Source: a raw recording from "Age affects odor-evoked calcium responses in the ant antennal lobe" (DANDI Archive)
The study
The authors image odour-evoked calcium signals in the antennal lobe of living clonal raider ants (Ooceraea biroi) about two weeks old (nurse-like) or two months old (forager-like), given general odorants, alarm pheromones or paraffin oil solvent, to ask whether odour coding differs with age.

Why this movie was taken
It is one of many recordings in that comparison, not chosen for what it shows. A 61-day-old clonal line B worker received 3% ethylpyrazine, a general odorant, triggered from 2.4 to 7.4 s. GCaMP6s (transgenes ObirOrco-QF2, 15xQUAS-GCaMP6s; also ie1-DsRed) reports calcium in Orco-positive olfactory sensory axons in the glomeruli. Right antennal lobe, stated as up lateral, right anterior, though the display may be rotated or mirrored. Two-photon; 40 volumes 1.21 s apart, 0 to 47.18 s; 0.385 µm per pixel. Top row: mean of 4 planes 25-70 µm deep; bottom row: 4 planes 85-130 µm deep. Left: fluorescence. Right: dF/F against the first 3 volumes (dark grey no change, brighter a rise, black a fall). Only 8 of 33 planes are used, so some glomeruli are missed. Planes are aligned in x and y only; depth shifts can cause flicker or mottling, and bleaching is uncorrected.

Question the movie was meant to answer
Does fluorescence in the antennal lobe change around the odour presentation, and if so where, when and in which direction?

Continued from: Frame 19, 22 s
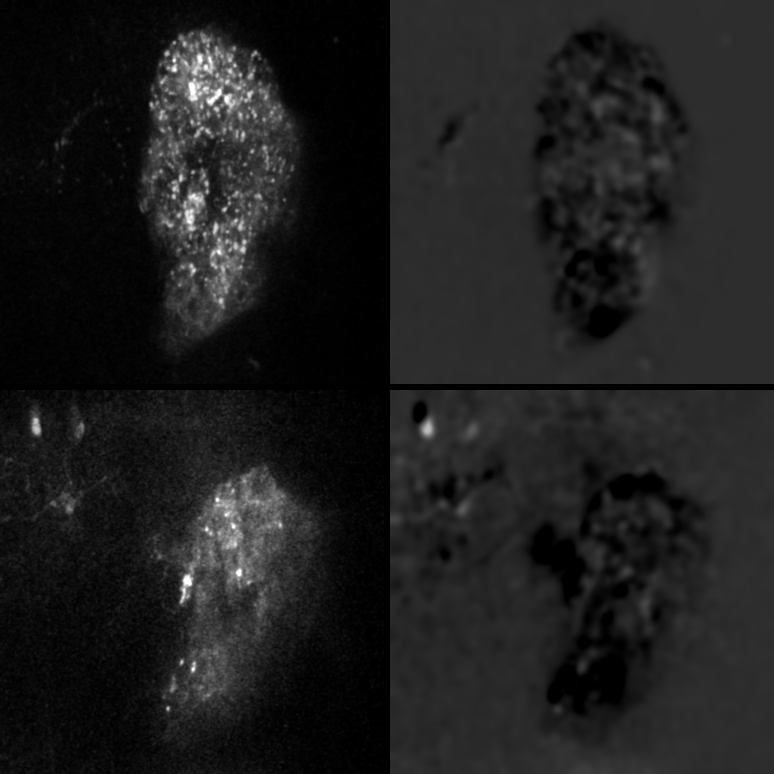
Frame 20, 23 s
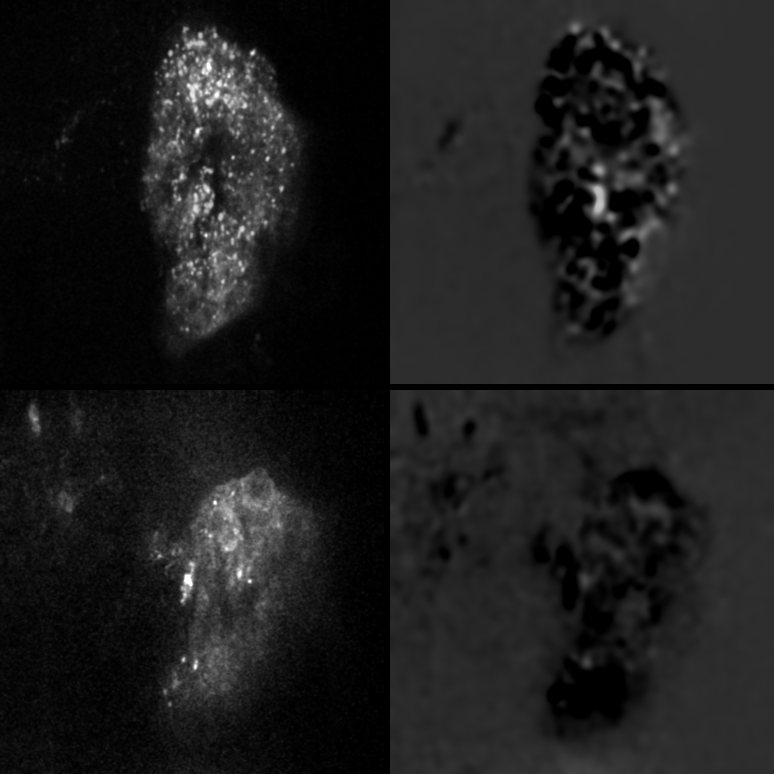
The antennal lobe is displaced still further about 16 s after ethylpyrazine ends, and the shallow neuropil now changes more than at 22 s. Deep losses of GCaMP6s signal interleave with gains from wide apex to narrow end, with a smoother gain along one flank. The strongest gain is a crescent beside the dim core, bordered by loss: the bright terminals there have shifted toward the core and changed shape. Local calcium entry is possible, but a crescent paired with loss fits moved axons better than a filled glomerulus.

The compact loss at the shallow tip breaks up as terminals fill that end again, so its axons had not simply been silenced. In the deep planes, rounded, probably glomerular outlines sharpen near the apex while the branching processes and isolated structures outside the lobe fade, again implicating depth. The deep narrow end stays dark, where bleaching or lower calcium could add to displacement. The faint central elevation is no longer separable from this mottling.

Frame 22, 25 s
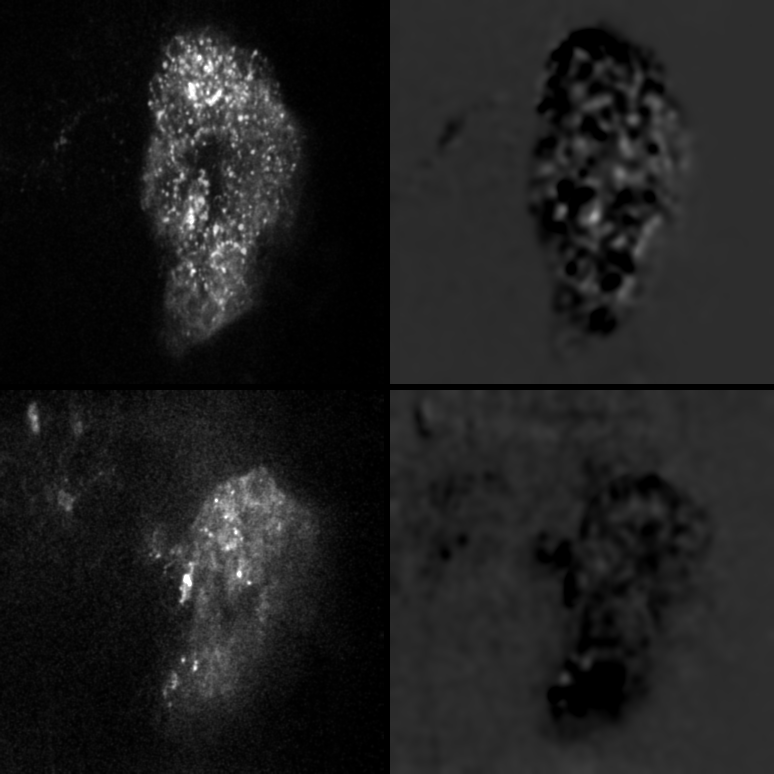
The antennal lobe partly relaxes from its large excursion about 17 to 18 s after ethylpyrazine ends, but does not regain its baseline position. Most of the return happens by 24 s: the GCaMP6s crescent beside the shallow core shrinks to a small spot and the flanking losses break up. Calcium clearance could dim a crescent, but it would not also refill neighbouring terminals, so displacement remains the better explanation. By 25 s a ring-like, probably glomerular outline stands out near the waist, the compact loss at the tip has re-formed, and the apex edge is dark, suggesting a new tilt.

In the deep planes, the apex recovers only in part, from about 31% to 19% below baseline, and the isolated structures outside pass through a gain-loss pair to near baseline. The narrow end stays strongly dark, near 40% below baseline. A lasting local tilt probably explains this, since the waist cluster also remains reduced, but bleaching or lower axonal calcium becomes harder to exclude. The shallow mottling still prevents any focal rise beside the core from being read.

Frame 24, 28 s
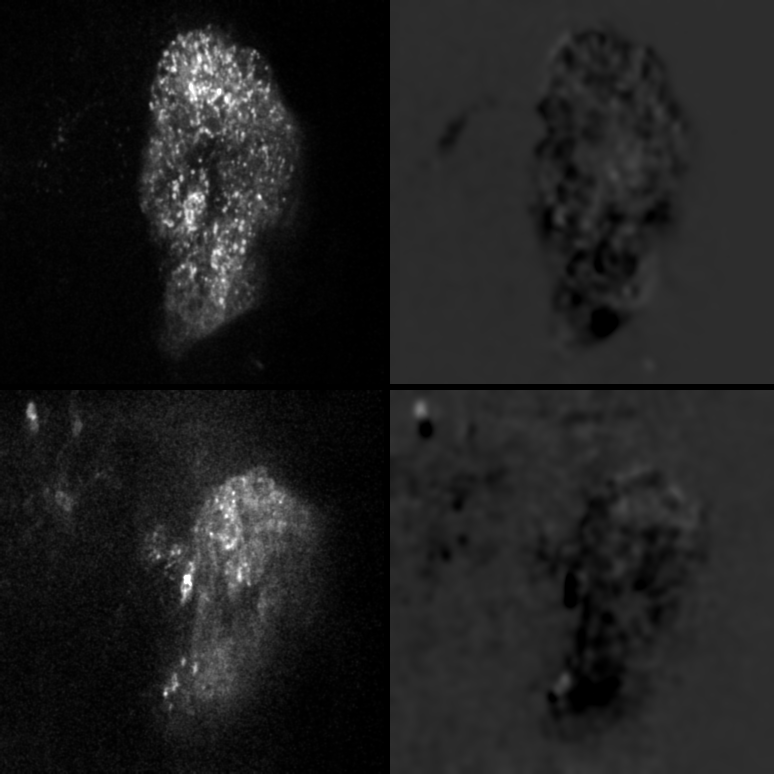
The antennal lobe relaxes from its large excursion about 20 s after ethylpyrazine ends, and most displaced shallow terminals return toward baseline position. The mottling is only somewhat weaker at 27 s, then largely clears within one volume, and the ring-like outline near the waist goes with it. The narrow tip does the reverse: its loss of GCaMP6s signal shrinks at 27 s, then returns as a compact, rounded patch, as at 17 and 21 s. Lower calcium in one glomerulus could look like this, but its reappearance with a recurring lobe position favours axons leaving the planes.

With the mottling gone, the patch beside the shallow core can be read again. It is about 10% above baseline, against 16 to 17% at 19 to 21 s and 31% at 12 s. Slow decline fits a fading weak calcium signal, but bleaching and incomplete return of the terminals also lower it, so its decay cannot be timed.

The deep apex and waist cluster largely recover, but the narrow end stays dark. The cluster's recovery weakens the case for a shared tilt, although a gain beside that loss still suggests some displacement; bleaching or lower axonal calcium may contribute.

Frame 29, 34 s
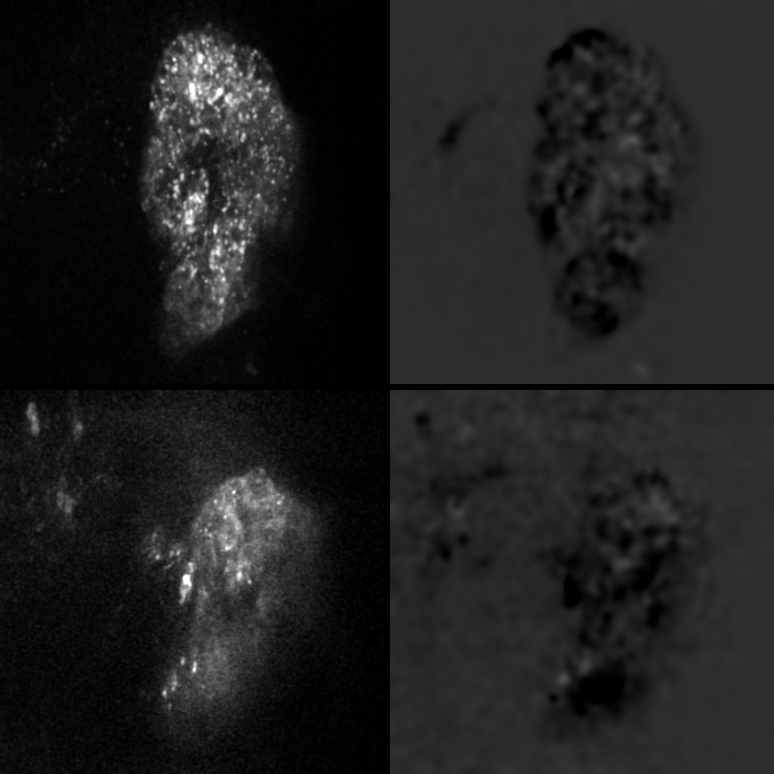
The antennal lobe makes another lengthwise excursion, then settles into a different position by about 27 s after ethylpyrazine ends. At 29 s GCaMP6s signal falls across the shallow narrow end while the wide apex brightens along its edge at both depths, repeating the opposed-end pattern of 15 s more strongly. The wide part largely settles by 31 s, but the narrow end keeps a dark flank until 33 s, so the two ends again recover separately. By 34 s the tip's compact loss is breaking up and the shallow apex edge has gone dark, opposite to 29 s. Changing odour input could not shift these outlines, so movement remains the better explanation.

The deep narrow end's solid loss breaks into finer mottling at 29 s and returns at 30 s. That brief reversal means displacement causes at least part of it, although bleaching or lower axonal calcium may add to the lasting loss.

The faint central elevation survives as patches, and no whole glomerulus shows a sustained rise.

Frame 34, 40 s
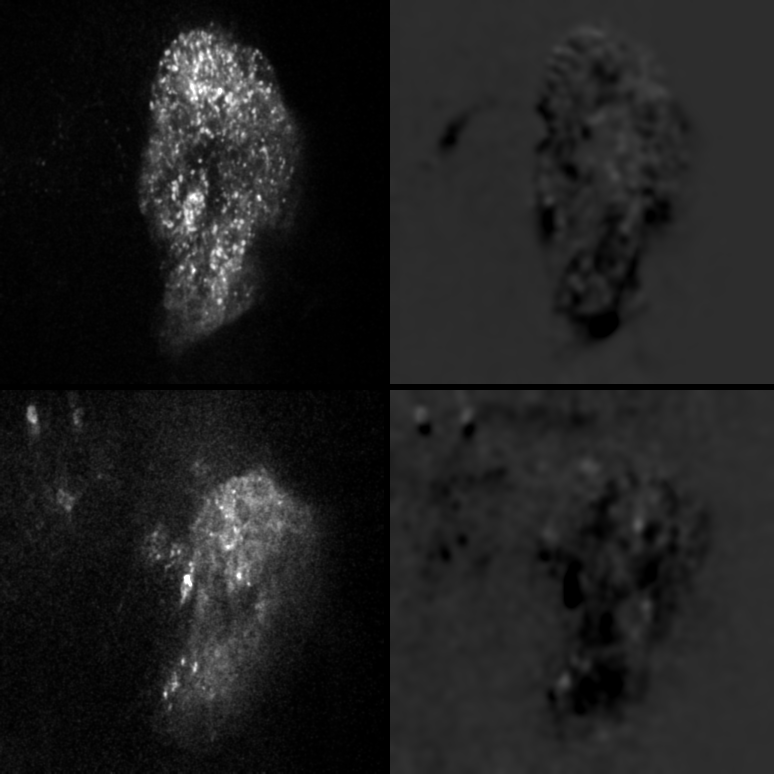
The antennal lobe keeps shifting about 32 s after ethylpyrazine ends, passing through familiar positions without returning fully to baseline. At 35 s the shallow narrow end regains its dark flank and the wide apex loses its dark edge. At 38 s GCaMP6s loss moves toward the waist as the apex edge brightens, but by 40 s the wide part has mostly settled while the dark flank and compact tip loss are back. Axonal calcium alone would not move these borders. Both isolated structures beside the deep lobe show matching gain-loss pairs by 39 s, supporting tissue displacement.

The deep apex brightens diffusely at 35 to 36 s, then darkens by 39 s, without outlining a glomerulus. The deep narrow end's solid loss spreads toward the waist, then becomes patchy. Bleaching may add to its lasting dimness, but cannot explain this rearrangement.

The faint central elevation in the shallow lobe remains patchy, so an odour response is still not established.

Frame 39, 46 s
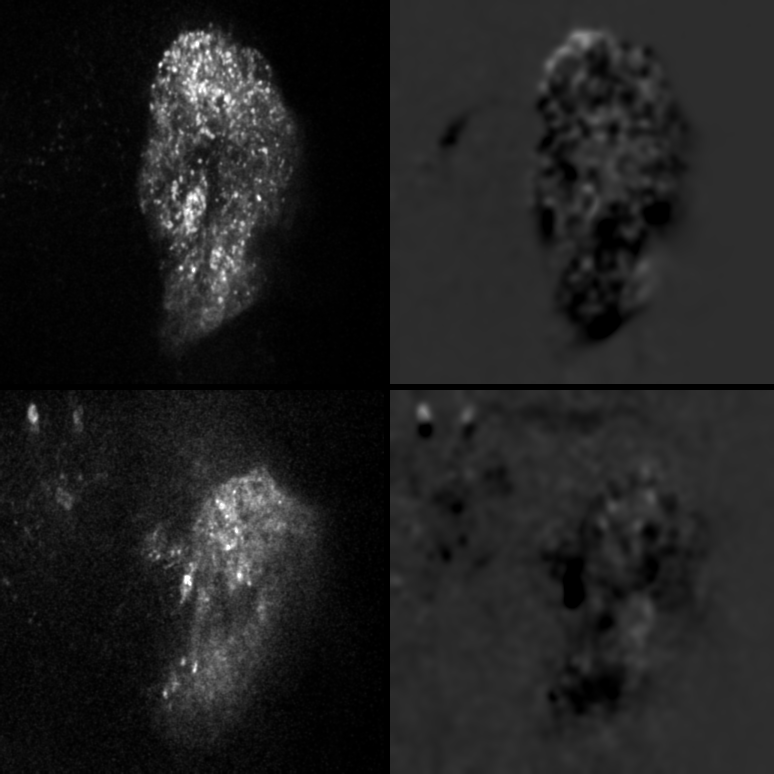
The antennal lobe shifts again and has not regained its baseline position about 39 s after ethylpyrazine ends. Within one volume, at 41 s, gains and losses of GCaMP6s signal mottle the whole shallow lobe, its wide apex brightens along the edge and a ring-like, probably glomerular outline returns near the waist. The mottling stays strong to 44 s, eases abruptly at 45 s, then partly returns at 46 s with a new gain along the narrow end's flank beside a loss. Axonal calcium would not move terminals back and forth like this, so displacement remains likelier.

The deep apex brightens in patches at 41 to 42 s, then fades. A smoother, roughly glomerulus-sized rise on the deep flank below the waist grows unevenly through 46 s. Spontaneous activity could produce it, but it comes far too late to suggest an odour response. The bright, compact body at the deep waist has meanwhile become the most solid loss, about 30% below baseline and still sinking while the lobe shifts back and forth. That slow fall exceeds the dimming of the deep lobe as a whole, so declining calcium in its axons may add to bleaching or drift. The narrow end's loss persists, with the same ambiguity.

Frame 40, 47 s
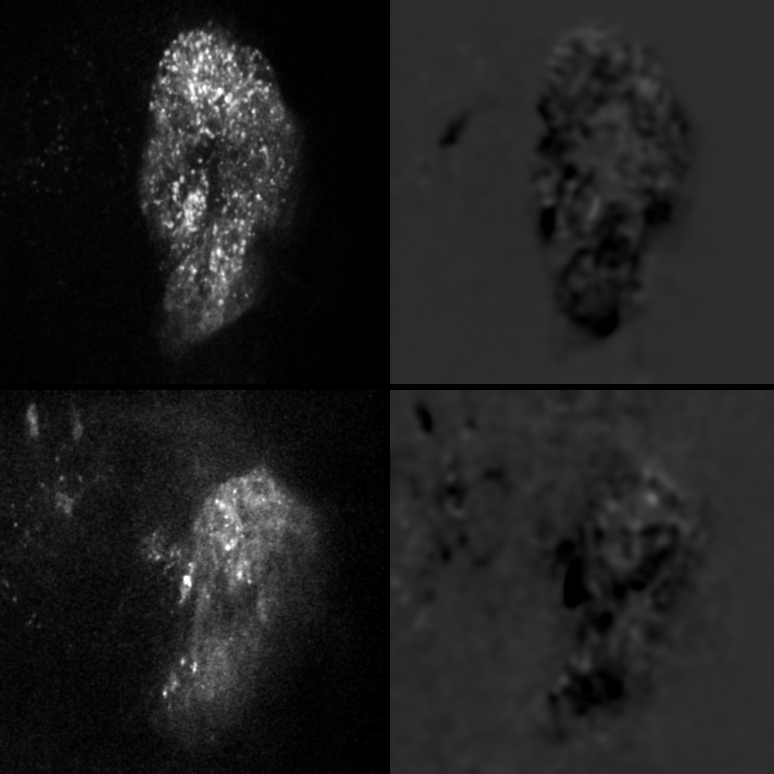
The antennal lobe shifts once more as the recording ends, about 40 s after ethylpyrazine stops, and the smooth rise on the deep flank breaks up within one volume. I had left spontaneous activity open for it. GCaMP6s usually decays slowly, and the rise goes just as a curved loss cuts across the deep neuropil above it, outlining a rounded, probably glomerular profile. Moving terminals therefore explain it better than calcium entering and clearing. Outside the lobe, one isolated structure changes from a gain-loss pair to almost pure loss, again implicating depth.

The shallow mottling eases and the gains at the apex edge and narrow flank fade, but the compact tip loss remains. The patch beside the shallow core is back near baseline on average, with only a few puncta still raised. In the deep planes the compact bright body at the waist and the narrow end stay dark, whereas the cluster beside them is only slightly dim. Displacement, bleaching or lower axonal calcium could each contribute.

One weak, focal rise beside the shallow core therefore remains the only candidate for a response to ethylpyrazine in these planes. It came late and has faded, and this recording alone does not establish that the odour caused it.

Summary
Orco-positive sensory axons from the antenna end in antennal-lobe glomeruli and pass odour information to local and projection neurons. GCaMP6s reports calcium in these axons, so a response should brighten particular terminals while their outlines stay fixed. Before the 2.4 s trigger, the lobe is at rest but already flickers at 1 s. During ethylpyrazine (2.4 to 7.4 s), the narrow end of the shallow lobe shifts at about 4 s, partly returns at 6 s and shifts again by 8 s.

From 7 to 8 s a patch about 13 µm across, beside the dim core of the shallow lobe, brightens. It reaches about 31% above baseline at 12 s, is near 17% at 19 s and 10% at 28 s, and is close to baseline by 47 s. Around it the lobe keeps moving: lengthwise excursions near 15 and 29 s, and widespread terminal displacement at 18, 22 to 25 and 41 to 44 s. Redrawn outlines, paired gains and losses, and changing structures outside the lobe indicate movement, including in depth. The deep narrow end darkens strongly by 17 to 18 s and stays reduced, and a bright compact body at the deep waist dims slowly throughout.

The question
The movie answers partly. Fluorescence changes in both directions around the odour. Most changes, at the shallow narrow end and deep waist, cannot be assigned to ethylpyrazine: the flank was already darkening by 2 s, recovered at 6 s while odour continued, and darkened again at 8 s with a shifted outline.

The exception is the rise beside the shallow core, the best candidate for a response. At 8 to 12 s the patch is about 16 to 29% brighter than at 4 to 6 s, when the lobe held nearly the same positions, and no other shallow patch rises as consistently once lobe movement is allowed for. It begins about 5 s after the trigger and peaks about 5 s after odour ends, which is late. Some glomeruli in carpenter ants also peak after the odour ends, though within a second and in projection neurons (PMC2841603). A second ethylpyrazine recording of this ant shows no rise there, so I call it a possible weak response, not an established one. Brief responses between volumes, or responses in unsampled planes, remain possible.

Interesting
First, the patch beside the core brightens as a few puncta that keep their place while the lobe moves (8 to 16 s). Weak calcium entry into a few axons is likelier than displacement, but my confidence is moderate, and lower that ethylpyrazine caused it. Alarm pheromone given to this same ant fills a compact shallow patch by 5 to 7 s, so a clear response can be seen despite movement. Repeated ethylpyrazine and paraffin oil trials, analysed by glomerulus across all 33 planes, would test it.

Second, the lobe revisits similar positions, and its two ends recover separately (15 to 34 s). Muscle, gut or haemolymph pumping may tilt or deform the brain. I am fairly confident of movement, but not of its cause. Simultaneous video of mouthparts and abdomen, with faster volumes, would test this.

Third, two deep regions dim for long periods. The narrow end is about 20 to 45% down from 17 s, where tilt, bleaching or lower axonal calcium could contribute. The compact body at the waist ends about 30% down, more than the deep lobe as a whole. In the second ethylpyrazine recording of this ant a body at the same place more than doubles in brightness from about 10 s and stays bright, so here it may be slowly losing calcium from an already active state. That is a guess. Three-dimensional registration, a calcium-insensitive marker in the same axons and no-odour recordings would separate these.

